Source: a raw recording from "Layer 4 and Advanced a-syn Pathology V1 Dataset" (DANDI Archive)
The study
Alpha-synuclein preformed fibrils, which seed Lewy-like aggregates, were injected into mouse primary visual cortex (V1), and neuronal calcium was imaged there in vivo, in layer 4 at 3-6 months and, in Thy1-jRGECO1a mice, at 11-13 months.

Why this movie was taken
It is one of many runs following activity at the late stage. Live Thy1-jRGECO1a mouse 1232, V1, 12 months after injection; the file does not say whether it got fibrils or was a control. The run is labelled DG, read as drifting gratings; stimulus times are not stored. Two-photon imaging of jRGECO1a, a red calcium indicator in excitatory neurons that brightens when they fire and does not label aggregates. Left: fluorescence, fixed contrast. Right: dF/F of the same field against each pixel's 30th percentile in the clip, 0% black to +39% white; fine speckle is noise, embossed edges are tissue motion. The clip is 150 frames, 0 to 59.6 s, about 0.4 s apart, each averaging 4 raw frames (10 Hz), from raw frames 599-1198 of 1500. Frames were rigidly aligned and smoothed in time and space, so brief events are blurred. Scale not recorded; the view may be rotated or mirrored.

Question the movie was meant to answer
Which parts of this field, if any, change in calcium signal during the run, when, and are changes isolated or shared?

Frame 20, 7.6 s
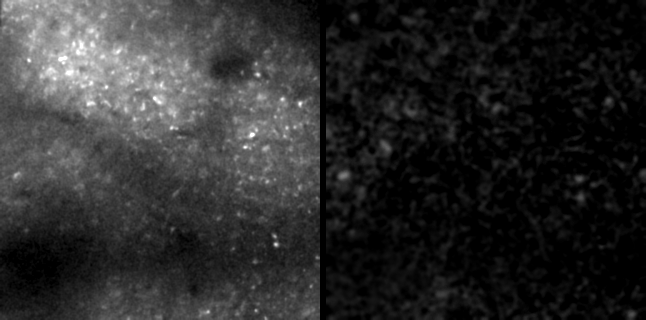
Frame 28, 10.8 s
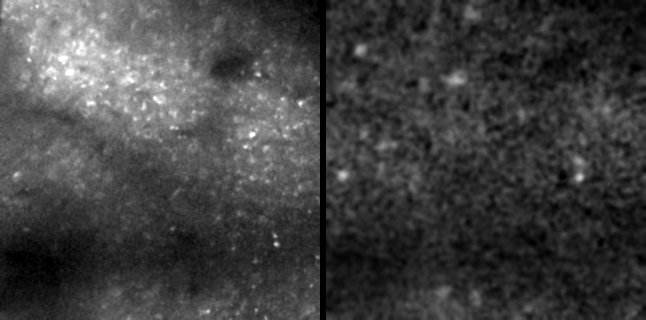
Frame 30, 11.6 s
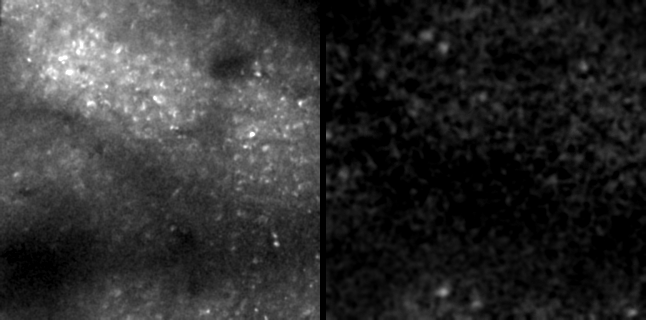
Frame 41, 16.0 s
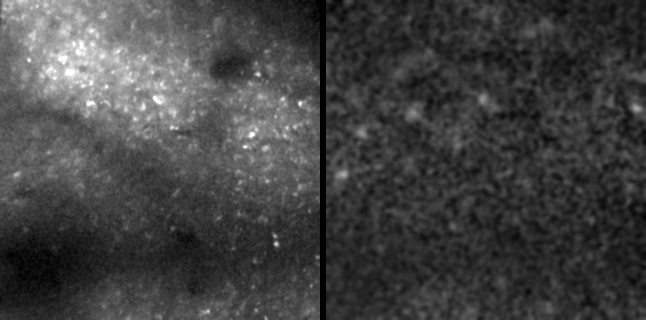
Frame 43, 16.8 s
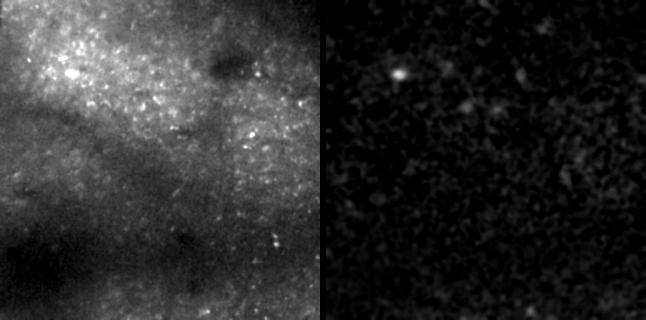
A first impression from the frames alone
Repeat responses of different neurons often fall about 12 s apart, three of the 4 s beats. Seen: the same positions are active at 4.8, 16.8 and 28.8 s (a central pair, with different members strongest), about 15.2 and 27.2 s (ring-shaped soma), 22.0 and 34.0 s (a soma beyond the gap, with the same nearby patch both times), 26.8 and 38.8 s (outer bright neuropil), and 35.6 and 47.6 s (the soma also active at 0.0 s). Inference: tuned cells may be answering a grating that returns every third cycle, which would recover stimulus order from the data. Caution: exceptions exist (ring-shaped soma at 33.2 s, no clear repeat at 40.8 s), and many cells and few shown frames make chance matches likely.

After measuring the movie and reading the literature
Some visual neurons refire three beats later
In this one-minute recording of mouse visual cortex the field brightens about every 4 seconds, and 21 of 83 measured cell-like spots fired twice three beats apart, more repeats than chance predicts here but not a steady cycle and not established in any of five other recordings.

The decisive tests, the stimulus script and the full 150 s run, are unavailable, and the pattern passes correction in none of five other movies. What follows concerns one 60 s clip.

Visual cortex neurons tuned to a grating should fire again when it returns. The first reader saw somata repeating 12 s apart and suggested a grating returning every third 4 s trial.

The beat is there: field brightness rises about every 4 s in all six movies, with phases clustered relative to acquisition start. That it marks stimulus trials is inferred, because the record holds no stimulus times.

The named cells are mixed. The soma beyond the gap is clear at 22.4 and 34.0 s, and a soma in the patch near it repeats at the same two times, though two neighbours fire only at the second. The outer and ring somata repeat loosely. The right-hand soma is subthreshold at 47.6 s and strongest at 55.2 s. The central pair is not a 12 s triplet.

Across the field, 21 of 83 regions have events three beats apart: 27 pairs where 10.5 are expected. Averaged over all bin phases, the excess survives beat permutation with correction over ten lags (p 0.003). It also survives removing the reader's named somata. So it is more than picked examples. But it fails at 5 SD, is marginal at 3 SD, disappears with light neuropil subtraction, and three of eleven beat pairs supply 16 of the 27 repeats. It is weak on the left side and absent in the first half. True intervals spread from 10 to 13.6 s.

A strict every-third-trial cycle predicts rises at six and nine beats, and there are none. Repeats in a few particular beat pairs fit similar gratings happening to recur in a non-cyclic order, about 45%. Chance, with co-active cells and only 14 beats, is nearly as likely at 40%. The same mouse's companion run has its largest excess at eight beats instead. Planted-repeat checks show that an effect as large as 30 extra pairs would be found in four of the other movies, but 15 often would not.

Motion and duplicate frames do not explain it, and temporal smoothing is far too short. The short excerpt could make a chance spacing look systematic.

No source paper was found. The nearest opened work, PMC8397766, shows repeated tuned responses to twelve directions in a known order, and PMC6181368 shows tuned jRGECO1a cells. The biology is ordinary. What remains is an untested hint that lost trial order might be partly recoverable. Nothing here bears on alpha-synuclein, since this mouse's treatment is unstated.

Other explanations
(1) Statistical accident from 14 beats and shared activity: a few co-active beat pairs carry most of the effect, it fails at 5 SD and in the first half, and the lag was first picked by eye in this clip. Against: phase-averaged, lag-corrected p 0.003; holds without the named cells and, weakly, without the right patch (max-lag p 0.03). About 40%.
(2) A grating returning strictly every third trial (the reader's form): predicts rises at six and nine beats and in the first half; none seen, although the first-half test has few events. About 5%.
(3) Endogenous or state-driven recurrence unrelated to grating identity: running, pupil and stimulus are not supplied, so untested. About 7%.
(4) Motion, splice, averaging, excerpting or display: residual shift at most 0.5 px, one frame above 0.5 px, omitting it leaves 27 pairs, shift autocorrelation at 12 s is -0.06, no duplicate frames. Smoothing over neighbouring 0.4 s frames spreads an event by about 1 s and cannot by itself make 12 s repeats (inference). Out-of-plane motion and neuropil spill-in are not fully excluded. The excerpt itself limits the test: 60 of 150 s can make a chance spacing look systematic, which belongs with rival 1. About 3%.

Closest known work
Nearest: PMC8397766 (passages read): mouse V1 two-photon, 12 grating directions shown in order, 2 s on and 4 s grey, 8 repeats, stable tuned responses. Same: cells fire again when their direction returns. Differs: known fixed 12-step order, GCaMP6s, no fibril study, no inference of order from activity.
PMC6181368 (passages read): Thy1-jRGECO1a mice, anesthetized, V1, gratings in eight directions, subsets of cells tuned. Same indicator and promoter; known stimulus.
PMC7092962 (passages read): V1 gratings in 16 directions with long blanks; responsiveness depends on depth.
PMC8643497 (passages read): cortical circuit function in vivo after striatal fibrils; keyword search found no grating experiment.
Left as new: only the three-beat spacing in one unlabelled clip. The literature search was not exhaustive.

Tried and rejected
- Strict three-beat cycle: not supported, lags six and nine flat.
- Common stimulus order across runs: not supported in 10 movie pairs.
- Same cells in main and rec_16238675: no field match found (image cross-correlation 0.083 against 0.078 background).
- Motion and duplicate frames: no support.
- My earlier statement that the nearby patch did not repeat: withdrawn, one soma does.
- Test run on the second pass: bin-phase averaging, three thresholds, neuropil coefficients 0.4, 1.0 and 1.2, patch removal, beat-pair removal, planted-repeat power.
- Other movies show excess at other lags instead: one or two beats in rec_16238693 and rec_16238588, eight in rec_16238675.
- Cannot be run: full 150 s autocorrelation, comparison with the stimulus script, behaviour.

